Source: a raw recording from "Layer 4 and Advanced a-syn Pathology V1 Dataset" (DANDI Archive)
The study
Alpha-synuclein preformed fibrils, which seed Lewy-like aggregates, were injected into mouse primary visual cortex (V1), and neuronal calcium was imaged there in living mice: layer 4 at 3-6 months after injection, and another mouse line at a later stage. The files do not say whether this mouse received fibrils or was a control.

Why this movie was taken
It is one of many raw runs collected to follow V1 activity; nobody chose it for what it shows. It is a spontaneous activity run in a live Scnn1a-Cre:GCaMP8s mouse, 5 months after injection. Two-photon imaging shows GCaMP8s, targeted mainly to layer 4 excitatory neurons; it brightens when they fire and does not label aggregates. Left: fluorescence, fixed contrast. Right: same field, rise above each pixel's 30th percentile in this clip, 0% (black) to +98% (white); fine speckle is noise, embossed edges are tissue motion. The clip is 59.6 s of a longer run: 150 frames, 0.4 s apart, each averaging four raw frames (10 Hz), so faster changes are blurred. Frames were rigidly aligned and smoothed; bleaching was not corrected. Scale and depth are not given; orientation may be rotated or mirrored.

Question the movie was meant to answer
Which cells, if any, change in calcium signal during a spontaneous run, when, and are changes isolated or shared across the field?

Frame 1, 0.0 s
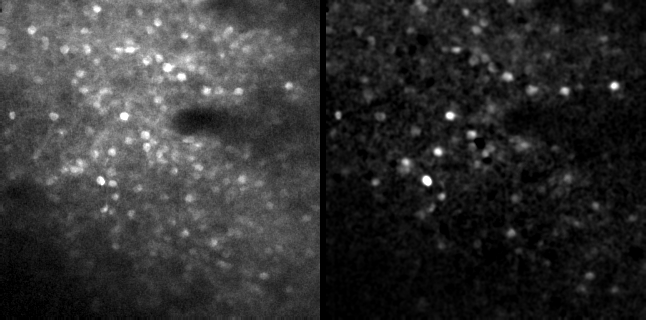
Layer 4 excitatory neurons in V1 receive visual input from the thalamus, excite one another and pass activity mainly to the upper layers, while local inhibitory cells, not targeted here, restrain them. When a neuron fires, voltage-gated channels admit calcium, which binds GCaMP8s and brightens it; the signal falls as calcium is pumped out, so it follows recent firing rather than single spikes at this frame rate. In a spontaneous run, activity reflects ongoing thalamic and recurrent drive and the animal's arousal. The run can show whether neurons fire singly or together. Seeded alpha-synuclein could alter that balance, but this mouse's treatment is unknown and aggregates are unlabelled.

The clip opens with a scattered subset of neurons already active: about ten compact somata stand well above their own baselines, the strongest a cell among the lower-left group, while most labelled cells are near baseline. A few somata, including two beside moderately active neighbours, sit below their usual level, so they are probably quieter now than in much of the clip. The neuropil is only weakly raised, which argues against a strong field-wide event at this moment. The dark elongated gap among the cells is probably a blood vessel, which carries no indicator.

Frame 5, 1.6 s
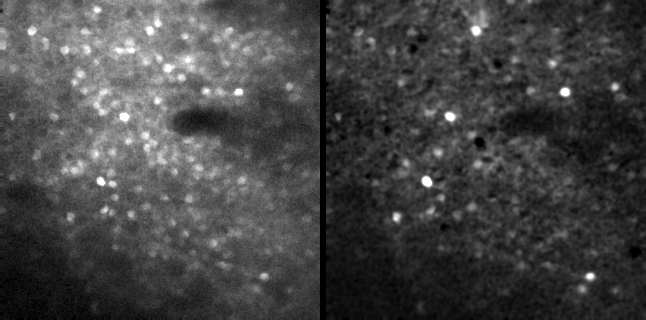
The active set turns over cell by cell, and then a weak shared rise spreads over it. The strongest lower-left cell and the bright cell left of the presumed vessel stay high throughout, which suggests repeated firing, because a single brief burst would probably have begun to fade. Cells above the vessel's left end and far to its right decline, as expected when firing slows and calcium is cleared, while another above its right end strengthens. A cell near the lower-left edge and one at the lower right climb from about 0.8 s, and a cell near the top climbs steadily to its peak at 1.6 s, so recruitment is staggered and spatially scattered.

At 1.6 s the neuropil also brightens across the field, by about 16% since 0.4 s. This could reflect calcium in many dendrites and axons receiving common thalamic, recurrent or arousal-linked drive. However, the unlabelled vessel lumen brightens by nearly the same fraction, so out-of-focus light, a focal shift or a frame-wide brightness change may supply much of it. One soma stays well below its baseline, so the rise does not recruit every cell.

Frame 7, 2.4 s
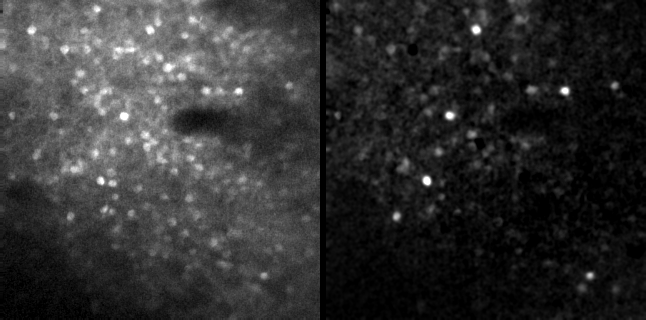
The shared neuropil rise subsides within 0.8 s, while the most active somata stay bright, so the background and cell-body signals separate. The background falls progressively and is near baseline by 2.4 s, most completely on the right and lower right. This would fit a brief pulse of common input, after which dendrites and axons clear their calcium, but the vessel lumen dims in proportion, so a frame-wide optical change could produce much of the fall.

The strong cells near the top, above and left of the vessel and in the lower-left group remain well above their own baselines. Continued firing probably replenishes their calcium, though slow clearance after an earlier burst could also hold the signal up. The lower-right cell dims moderately, and several weakly raised somata around the lower-left group fade with the neuropil, perhaps because part of their signal came from surrounding processes. The low soma near the centre remains below baseline, so the shared rise neither recruited it nor was followed by its recovery.

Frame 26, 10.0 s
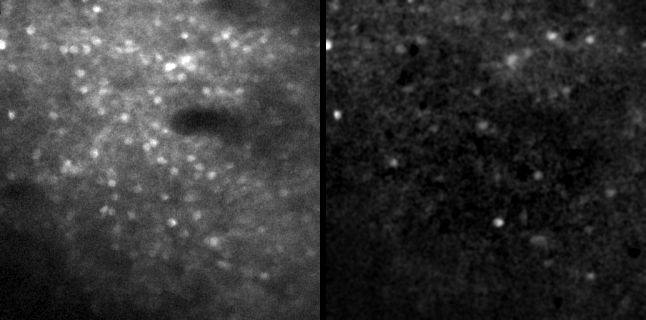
Activity in this patch of layer 4 passes through a broader, staggered episode and then collapses to a sparse, mostly different set of cells. At 2.8 s more than a dozen somata brighten within about a second as the neuropil rises again: a tight trio left of and below the vessel, cells above and below it and, by 3.2 s, a left-edge cell. This suggests a second pulse of common drive. The trio's position includes the soma noted as low near the centre, so that cell was probably quiet rather than unresponsive. It has largely dimmed by 4.8 s, while a lower-left cell peaks, so recruitment is shared but not synchronous.

The lower-right cell stays strong until about 8 s, probably through repeated firing. The other persistent cells fade, the top cell early, the lower-left and left-of-vessel cells more slowly, as firing wanes and calcium is pumped out. Thirteen or more somata then drop together between 7.2 and 9.2 s as the image softens, so defocus probably exaggerates the collapse. By 8.8 s few remain clearly raised apart from the left-edge cell. Upper-right somata brighten by 9.2 s and one below centre at 10.0 s, with a diffuse glow above the vessel that may be active processes or out-of-focus cells.

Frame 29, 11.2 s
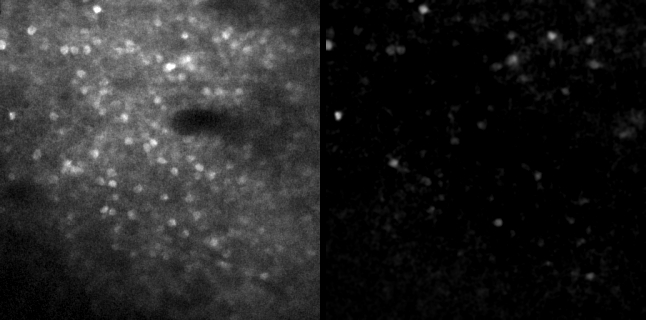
The patch settles into a quieter state, with the shared background falling away while a few neurons fade on their own schedules. The neuropil drops progressively and is at or below baseline across most of the field by 11.2 s, probably because common drive to dendrites and axons has waned. The somata also look crisper than at 10.0 s, so a small focal change may account for part of the fall.

The soma below centre stays bright until 10.4 s and then fades over less than a second, fitting a short burst followed by calcium clearance. An upper-right cell peaks at 10.4 s and declines more gradually. A cell at the top edge comes up by 10.4 s and another at the upper right by 10.8 s, both while the neuropil falls, so individual neurons are still being recruited without a field-wide rise. The glow above the vessel persists and narrows, which favours local activity over a momentary shift.

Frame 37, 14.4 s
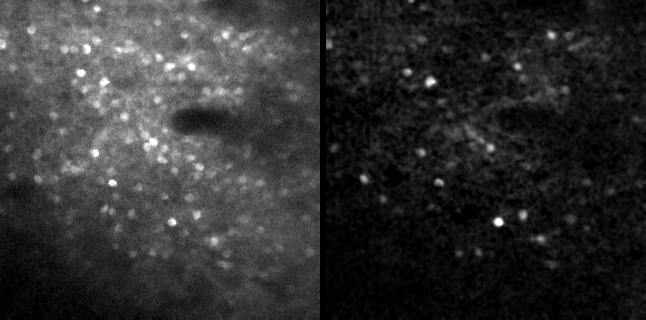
The patch falls to its quietest point so far at 12.0 s, then rebuilds activity through a staggered set of neurons. By 12.4 s several upper-left somata rise weakly while the right side stays near baseline, and at 12.8 s the neuropil lifts more widely, suggesting renewed common drive. That lift has gone by 13.2 s, yet a soma below centre holds its level and one at the lower left of the vessel keeps climbing, so they are firing themselves and not just picking up surrounding signal.

Recruitment then shifts. The below-centre soma strengthens further from 14.0 s, probably through repeated firing, while the cell by the vessel dims after its peak at 13.6 s. An upper-left cell appears by 14.0 s and strengthens sharply by 14.4 s, and a compact soma replaces the fading glow above the vessel. The neuropil also rises again, with streaks beside the vessel that may be active dendrites or axons, though slight tissue motion could contribute. Shared rises thus coincide with largely cell-specific activity.

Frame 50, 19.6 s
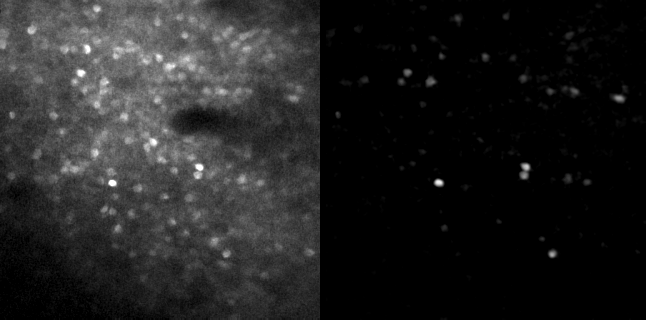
The active set in this patch of layer 4 hands over to new neurons across two short shared rises, and outlasts them. The neuropil drops at 15.2 s, lifts from 16.0 to 16.8 s, falls to baseline at 17.2 s, lifts again at 17.6 to 18.0 s, and is near or below baseline by 19.6 s, probably as common drive comes and goes, although slight focal shifts could contribute.

The below-centre soma stays strong until 16.8 s, then fades almost to baseline by the end, consistent with its firing waning and calcium being cleared. The upper-left cell also declines, while its neighbour peaks at 18.0 s. Below the vessel, two touching cells rise together at 16.0 to 16.4 s, and the upper one pulls ahead strongly by 16.8 s; shared input or a direct connection could link them, but so could optical overlap. A lower-left cell, already raised, peaks around 18.0–18.8 s.

A lower-right soma rises at 16.0–16.8 s, fades, then jumps again at 19.2 s, together with the lower touching cell, during only a faint lift of the neuropil. Both jumps far exceed their surroundings, so they are probably renewed firing, already easing at 19.6 s.

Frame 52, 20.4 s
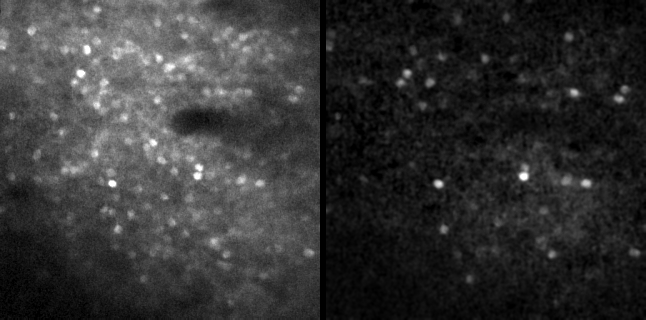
A new shared rise sweeps the patch within 0.4 s, while individual neurons keep their own timing. The neuropil is still near baseline at 20.0 s but is raised across most of the field by 20.4 s, most clearly below and to the right of the touching pair, where the rise is about 24% against 10% above the vessel and at the upper left. That regional difference favours common drive reaching part of the patch more strongly, although the vessel lumen also brightens by about a fifth, so a frame-wide optical change could account for part of it.

In the touching pair, the upper soma fades as its partner brightens, already by 20.0 s. These opposite changes weaken the earlier optical-overlap explanation and favour two separately firing cells. To their right, one soma jumps at 20.4 s, well beyond the surrounding neuropil, suggesting a fresh burst. Weaker rises appear at the right edge and lower left. The lower-right soma dims at 20.0 s and only regains its 19.6 s level with the shared rise, so its own firing has probably waned.

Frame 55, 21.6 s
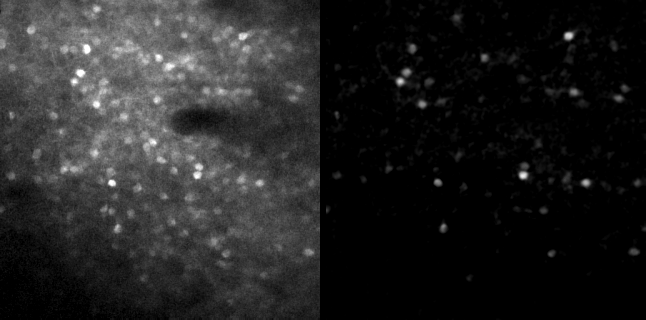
The shared pulse drains out of this patch of layer 4 over about a second, while recruitment shifts to single neurons. The neuropil is already lower in the upper left by 20.8 s, lingers at the lower right, and is at or below baseline across most of the field by 21.6 s. Common drive has probably waned and processes are clearing calcium, although the vessel lumen dims in proportion, so a focal or frame-wide change could exaggerate the fall.

The lower cell of the touching pair stays bright, probably through continued firing, while its partner keeps fading. To their right, the soma that jumped at 20.4 s peaks around 20.8 s and then declines slowly, consistent with a short burst, while the dimmer cell beside it fades with the neuropil, so part of its signal may have been background.

Against this fall, an upper-right soma brightens sharply by 21.2 s, and an upper-left soma jumps at 21.6 s. These rises reflect their own firing, perhaps late responses to the pulse. A second upper-left soma also edges up at 21.6 s, but it had already risen with the pulse and so is not a clear late responder.

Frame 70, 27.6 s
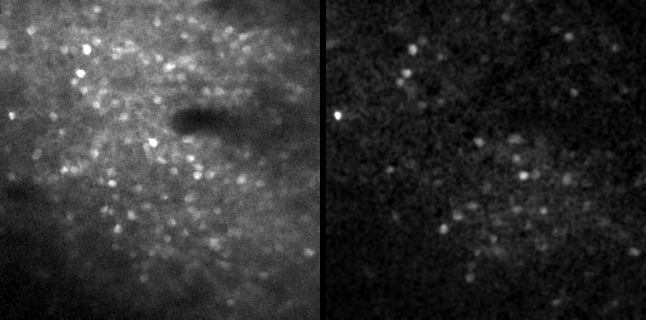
The patch hands activity from one small set of neurons to another, between several weak shared rises. The lower cell of the touching pair and a lower-left soma strengthen to about 23.6 s, dip, peak again near 25.2 s and then decline gradually, probably as a second burst ends and calcium is cleared. The upper-right soma is also strong until then but much weaker by 24.8 s.

New recruits follow. A soma below the left end of the vessel appears by 24.8 s and peaks near 25.6 s. A left-edge cell, near baseline at 24.8 s, is bright by 25.6 s and still strong at 27.6 s, probably through sustained firing, and two upper-left somata join from 26.4 to 26.8 s. The dimmer cell beside the fading soma right of the pair rises around 23.6 s and outlasts it, so it probably fires itself and is not just picking up background.

The neuropil lifts weakly at 24.0 and 25.2 s, falls, then lifts more broadly from 26.8 to 27.6 s, most clearly below the vessel, where several somata rise modestly. This fits repeated common drive, though a slight focal shift could contribute.

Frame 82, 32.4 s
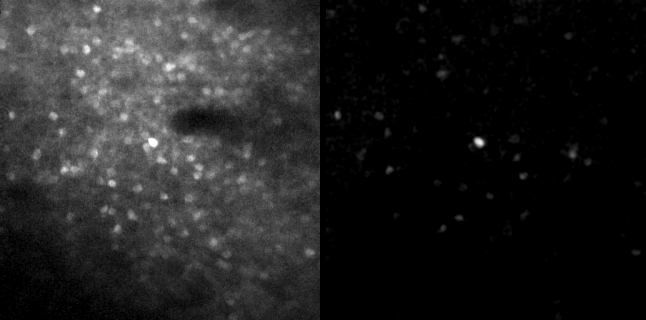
Activity in this patch of layer 4 narrows from many modestly active neurons to essentially one strong cell, while two shared rises drain away. The first neuropil rise persists at 28.4 s and falls by 29.2 s; after a brief lift at 29.6 s, a weaker one holds from 30.4 to 32.0 s, and by 32.4 s most of the field is at or below baseline. Common drive has probably waned, though slight tissue motion could sharpen these swings.

The lower cell of the touching pair, below the vessel, jumps with the brief lift at 29.6 s, then stays bright at 30.0 s when the neuropil has fallen to baseline, so most of its signal is its own firing. By 30.8 s it has dropped near the level of its dimmer neighbour, fitting a short burst followed by calcium clearance. The left-edge cell and upper-left somata fade over several seconds.

The soma below the vessel's left end, nearly at baseline by 30.8 s, jumps by 31.6 s and stays bright as the second rise collapses. Shared input may have triggered this renewed firing, but did not recruit its neighbours comparably.

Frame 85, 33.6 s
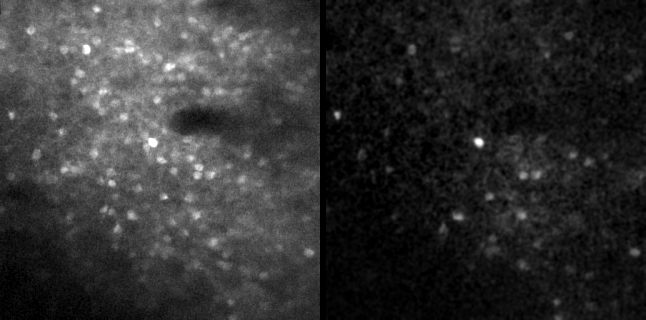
The patch rebuilds from its quiet point: a new shared rise begins below the vessel, and a few neurons join the one already firing strongly. The neuropil lifts weakly at 32.8 s, slips back in places at 33.2 s, and by 33.6 s is raised over much of the field, most clearly below the vessel. This suggests returning common drive that favours that region, though a slight focal shift could contribute.

The soma below the vessel's left end stays bright through the whole interval, so it is probably firing repeatedly. The lower cell of what looks like the earlier touching pair jumps at 32.8 s, then eases as the soma to its right climbs to a similar level by 33.6 s. Their staggered timing points to separate firing, even if shared input reaches both. A soma farther below also strengthens by 33.6 s. The left-edge cell peaks around 32.8–33.2 s and then dims while the neuropil rises, probably because its own brief burst is ending.

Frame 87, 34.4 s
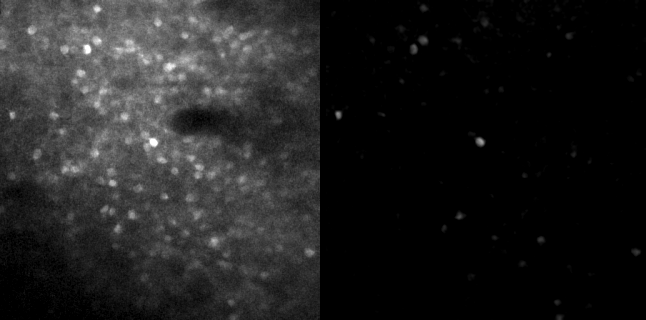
The shared pulse in this layer 4 patch ends within 0.8 s, leaving a few neurons active. The neuropil is already low around and above the vessel by 34.0 s, lingers below and to its right, and is at or below baseline almost everywhere by 34.4 s. A similar order followed the pulse at 20.4 s, so common drive may outlast elsewhere in that lower-right region. The whole frame, vessel lumen included, dims by nearly a fifth, so a focal or other optical change probably exaggerates the depth of this fall.

The touching-pair cell and the soma to its right fade with the neuropil to near baseline, so their bursts were probably brief and partly inflated by surrounding signal. The soma below the vessel's left end eases but stays strongest, fitting slowing firing or slow calcium clearance. Two adjacent upper-left somata dip at 34.0 s and return by 34.4 s to about their 33.6 s level, although the background has collapsed around them. Some of this is probably their own firing, but it is too small a change to show a delayed response to the pulse.

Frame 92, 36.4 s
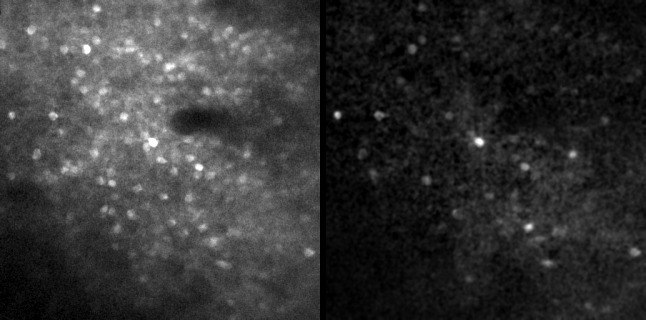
This patch of layer 4 recovers from its lull through two weak shared rises, with activity concentrated below and to the right of the vessel. The neuropil lifts from 34.8 to 35.2 s, falls back by 35.6 s, then brightens again at 36.4 s, most clearly at the lower right. This suggests repeated common drive, though one newly bright lower soma looks stretched at 36.4 s, so tissue motion may contribute.

The touching pair rises together by 35.2 s, but the lower cell fades first while the upper stays bright through 36.4 s. Shared input may start both, with firing lasting longer in one. A soma to their right jumps at 35.6 s, as the neuropil falls, then declines, fitting its own short burst. The soma farther below and the one at the vessel's left end ease slightly, then strengthen by 36.0–36.4 s, probably through renewed firing. The left-edge cell brightens to 35.6 s and then eases. The two upper-left somata climb until 35.2 s and ease only partly by 36.4 s, so their modest activity lasts about two seconds and spans the first rise.

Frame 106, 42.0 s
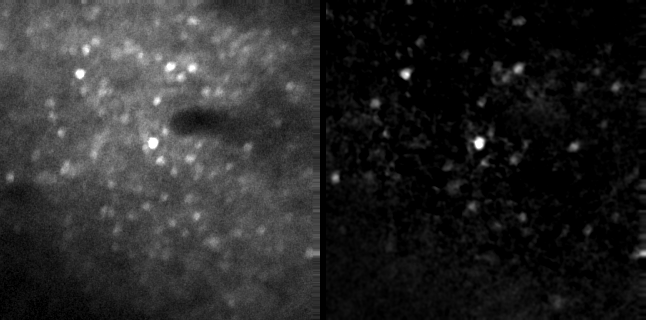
Activity in this patch of layer 4 moves from below the vessel to neurons above it and to the upper left. The shared rise recedes by 37.2 s, lingering again at the lower right, and lifts weakly once more at 37.6–38.0 s. The soma farther below stays bright through 38.4 s and then fades, while the left-edge cell dims sooner, probably as their firing wanes and calcium is cleared.

A soma above the vessel's left end jumps at 38.4 s, as that weak lift falls. It peaks again at 40.8 s and fades first, while its neighbour is brightest at 41.2 s. Shared local input could link them, but they keep separate time courses. A left-side soma flashes at 39.6–40.0 s, and an upper-left soma is strong by 41.2 s. The soma at the vessel's left end eases to a low at 40.4–40.8 s and is brightest at 41.6–42.0 s, which suggests renewed firing.

The neuropil stays weakly raised from 39.2 s and is near or below baseline almost everywhere by 42.0 s. Many somata blur and the clip's largest alignment shift occurs then, so tissue movement or defocus probably exaggerates this fall; weak single-cell changes here are uncertain.

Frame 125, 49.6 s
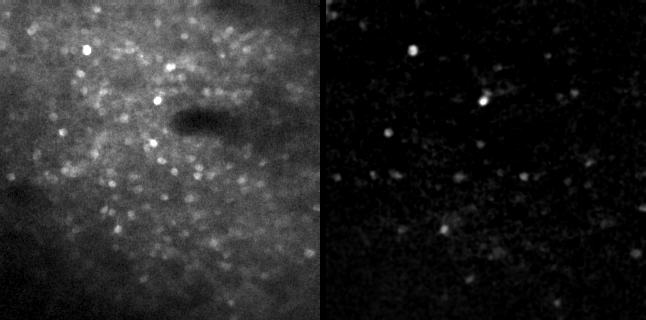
This patch of layer 4 drops into a deep lull, then recovers through two short shared rises that several neurons outlast. Somata are crisp again by 44.4 s, which supports defocus at 42.0 s, so changes across the first second or so remain uncertain. The soma at the vessel's left end fades over a couple of seconds, fitting waning firing and calcium clearance. A second left-edge cell, farther down than the one active earlier, jumps by 44.0 s and stays strong at 45.6 s while the neuropil is near baseline, so it probably fires without shared drive; the earlier left-edge cell stays silent.

The neuropil lifts from 46.4 to 47.2 s, first at the upper left and only later at the lower right, and is back at baseline by 48.0 s. A soma above and left of the vessel rises with it and keeps brightening to 48.8 s. An upper-left soma jumps at 46.4 s, fades, and returns with a second shared rise at 48.8–49.2 s, while its neighbour fades. Common input may have triggered sustained firing in only some cells. A left-side soma, raised at 43.2 s and then quiet, returns at 48.8 s and stays up at 49.6 s with the neuropil low, so part of this burst is its own.

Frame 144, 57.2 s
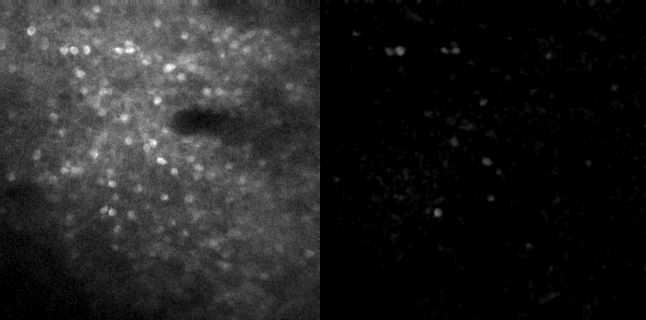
Activity in this layer 4 patch hands over from long-active neurons to a row near the top as the shared signal wanes. The neuropil lifts weakly at 50.0 s and, mostly at the lower right, at 50.8 s, when the lower cell of the touching pair jumps. By 52.0 s that cell has dimmed to match the soma on its right, then partly recovers in a stronger shared rise at 52.8 s and holds at 53.6 s while its neighbour fades, suggesting separate bursts despite shared drive. The left-side and upper-left somata also strengthen at 52.8 s.

Between 54.4 and 54.8 s about ten somata and the neuropil drop together. The whole frame, vessel lumen included, dims by about a fifth by 55.2 s, and crescent-shaped residues point to tissue motion, so this step is largely optical. Relative to their surroundings, the left-side soma and touching-pair cell do fade from then, and the soma above and left of the vessel and the upper-left soma more slowly by 56.0 s, fitting waning firing and calcium clearance. The frame brightness recovers at 56.0 s but most of these cells do not.

A top soma rises at 54.4 s and is brightest at 56.0 s, its left neighbour at 56.4 s. By 57.2 s this pair and two upper-left somata remain only modestly raised as the field quietens.

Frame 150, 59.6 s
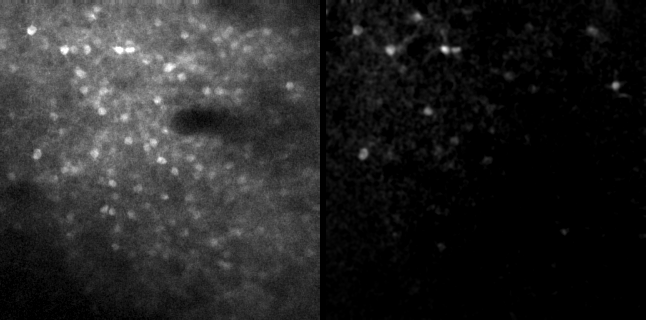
The patch passes through one more brief, faint shared rise, then ends with activity concentrated in the upper left. The neuropil lifts only slightly at 58.0 s as somata near the left edge and at the lower right jump, so these are probably single-cell bursts. The lower-right cell is almost at baseline by 58.8 s, fitting a short burst, while the left one fades more slowly.

By 59.2 s the neuropil is at or below baseline, yet a soma at the top edge and the left cell of the upper-left pair brighten, probably through their own firing. In the top pair, the right cell peaks at 58.0 s and fades before its left partner jumps at 59.6 s, so the two fire separately.

The last rise is strongest at the upper left, as at 46.8 s. The lower right brightens too, but less, and stays below its own baseline; a right-side soma also jumps. Common input may reach different parts of the patch at different times, though the vessel lumen brightens as well and uneven tissue motion could contribute. Across the clip, weak shared rises accompany mostly cell-specific firing; this cannot be tied to alpha-synuclein here.

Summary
Layer 4 excitatory neurons combine thalamic input with recurrent excitation, restrained by inhibitory cells. GCaMP8s reports their recent firing through calcium entry and slower clearance. The clip begins at its most active: ten or more somata were clearly raised for most of the first 7 s, and more than a dozen brightened together at 2.8 s. Over the next seconds this set turned over cell by cell; defocus around 9 s exaggerated its collapse, and activity was sparsest near 12.0 s.

Further shared rises came at intervals, including 12.8, 16.0–16.8, 17.6–18.0, 20.4, 26.8–28.8, 33.6, 36.4, 46.4–47.2, 48.8 and 52.8 s. Many subsided within a second. Individual neurons joined early, late or not at all, and some stayed bright between rises. Activity moved from below the vessel (33–37 s) to above it and the upper left (38–42 s), and ended mainly near the top at 59.6 s. Defocus exaggerated the fall at 42.0 s, and a frame-wide dimming the one at 54.8 s.

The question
The movie answers this partly. Many somata clearly change, mostly on separate schedules. The lower-left and left-of-vessel cells lead at 0.0 s, a left-edge cell at 3–10 and 26–28 s, the soma at the vessel's left end at 31.6–42 s, a second left-edge cell at 44–46 s, and the upper-left and top-pair cells at 59.6 s. Isolated changes are most convincing when a soma brightens or stays high while the neuropil is low, as at 21.6, 32.4 and 44.0 s.

Weak shared changes also occur (1.6, 20.4, 33.6 and 47.2 s), but the unlabelled vessel lumen and dim corner brighten and dim by nearly the same fraction as the neuropil. Out-of-focus fluorescence could carry real activity there, but focus, motion or a frame-wide brightness change could do the same, so their neural share is unknown. Similar swings occur in another run from this mouse and in another mouse. The field also dims by roughly a tenth over the clip, which makes early activity look higher and late frames quieter. The movie does not show spikes, the source of common drive, or any effect of alpha-synuclein.

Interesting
1. Shared rises faded last at the lower right around 21, 34 and 37 s, whereas those at 46.8 and 59.6 s favoured the upper left. These regional differences, up to about 16% of baseline, are harder to explain by a uniform optical change than the rises themselves. Common input may reach subregions differently, perhaps along the retinotopic map. Confidence is low, because tilt or uneven motion could mimic this. A calcium-insensitive red reference, pupil and running records, and retinotopic mapping would test it.

2. An upper-left soma jumped as a shared pulse ended at 21.6 s, as did an upper-right one at 21.2 s. They could be delayed recurrent followers or released from inhibition. The rises are fairly certain, but their link to the pulse rests on one clear example; at 34.4 s a different upper-left pair only regained its earlier level. Pulse-triggered averages over the full run, compared with shuffled times, would test the link; silencing local interneurons would test disinhibition.

3. A few neurons dominated repeatedly: one left-edge cell at 3–10, 25–30 and near 36 s, and the vessel-end soma at 25–42 s. This could be normal uneven firing or hyperexcitability. In somatosensory layer 2/3, nine months after fibrils were injected into the striatum, spontaneous activity and synchrony were raised (PMC8643497), but that is a different layer, area and age. Recurrence is moderately certain; its cause is unknown. Longer runs in identified fibril and control mice, followed by aggregate staining of the same cells, would help.

